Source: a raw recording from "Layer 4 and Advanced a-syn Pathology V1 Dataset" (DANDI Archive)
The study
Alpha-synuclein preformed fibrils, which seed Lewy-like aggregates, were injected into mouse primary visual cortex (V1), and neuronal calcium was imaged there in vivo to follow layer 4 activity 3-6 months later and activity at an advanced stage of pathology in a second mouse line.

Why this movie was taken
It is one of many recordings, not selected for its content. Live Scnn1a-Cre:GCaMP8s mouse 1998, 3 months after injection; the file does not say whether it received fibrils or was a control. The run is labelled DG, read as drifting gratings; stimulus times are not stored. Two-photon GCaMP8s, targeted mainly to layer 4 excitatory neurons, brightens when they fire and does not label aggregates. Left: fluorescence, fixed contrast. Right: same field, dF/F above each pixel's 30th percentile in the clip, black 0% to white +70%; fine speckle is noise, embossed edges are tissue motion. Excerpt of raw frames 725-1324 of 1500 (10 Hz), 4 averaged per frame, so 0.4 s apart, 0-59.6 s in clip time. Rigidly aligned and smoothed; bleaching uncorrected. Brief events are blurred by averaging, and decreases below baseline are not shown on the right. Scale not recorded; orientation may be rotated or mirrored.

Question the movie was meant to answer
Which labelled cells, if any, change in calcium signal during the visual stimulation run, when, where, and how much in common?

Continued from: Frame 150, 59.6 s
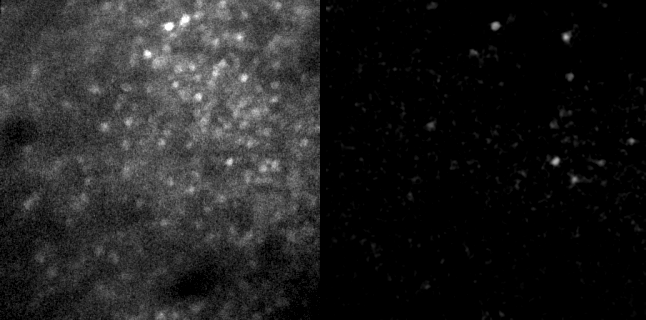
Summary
Layer 4 excitatory neurons receive thalamic visual input and pass it to other cortical layers. Spiking lets calcium in, which brightens GCaMP8s; clearance then lets the signal fade. Throughout this minute, activity stayed sparse and changed hands among scattered cells. About a dozen somata were raised at 0 s and more near 3 s. An overlapping ensemble formed at 14.8–15.6 s and broke up cell by cell by 18.4 s. One sparse-tissue neuron dominated from 22.8 to 26.0 s, further ensembles gathered at 31.2–32.4 s and near 38 s, and a different sparse-tissue neuron led at 46.0–48.0 s. A final small set rose around 58.4 s and was partly still bright at 59.6 s. Some responses lasted about a second, fitting brief bursts; others lasted 9–10 s, probably needing repeated spiking. One small neuron burst six times, every 4 s. Diffuse signal rose and fell with the same period while selected somata held. It was sometimes regional, and fine structure usually changed less than the mean, so neuropil calcium explains it better than light level alone; focus may contribute. Mean brightness drifted down only about 2%, so bleaching is minor.

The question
The movie answers this largely. Scattered somata clearly change, in and around the crowded group and in the sparse tissue, at different times throughout the clip. The 0, 15.6, 46.8 and 59.6 s frames show different sets; at 15.6 and 59.6 s, somata stand out against a low background. Cells overlap for a second or two, notably at 14.8–15.6 and 31.2–32.4 s, but rarely share both onset and end. At 30.4 s, broad lift and displacement make weak rises insecure. What cells have in common is timing: about one in eight carries a clear 4 s component, with differing phase. A stimulus cycle is the likeliest cause but unproven. Without stimulus times, nothing can be assigned to a particular grating; without treatment or a comparison, nothing to pathology.

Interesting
1. Two adjacent upper-edge neurons respond at different times: one is strong at 15.6 and 59.6 s, the other at 46.8 s, with a handover at 37 s. They may have different tuning, as expected from mouse V1's intermixed preferences [PMC5078743]. The alternation is fairly secure, its cause is not. Test with repeated, logged directions and motion-corrected cell traces.

2. Response durations differ greatly: the second upper-edge cell stays raised, with fluctuations, for about 10 s (37.6–48.0 s) and a crowded-group soma for about 9 s (26.4–35.2 s), while others flash briefly. Sustained drive or altered excitability could explain this; fibril seeding raised spontaneous activity in somatosensory cortex [PMC8643497]. I am moderately sure of the difference, unsure of the mechanism. Test with cell-attached recording and fibril-injected versus control mice.

3. Activity has a 4 s rhythm. One sparse-tissue neuron peaks at 6, 10, 14, 18, 22 and 26 s, and diffuse peaks recur about every 4 s from 2.8 to 58.4 s. A 4 s component in the diffuse signal also appears in three of five other recordings examined, including two other mice, which suggests an external clock such as the grating sequence. Gratings strongly modulate V1 neuropil [PMC5519560]. A uniform monitor light leak is unlikely, because the haze scales with local brightness. I am fairly confident of the rhythm, less of its cause. Test with stimulus logs, blank-screen runs and a calcium-insensitive reference fluorophore.

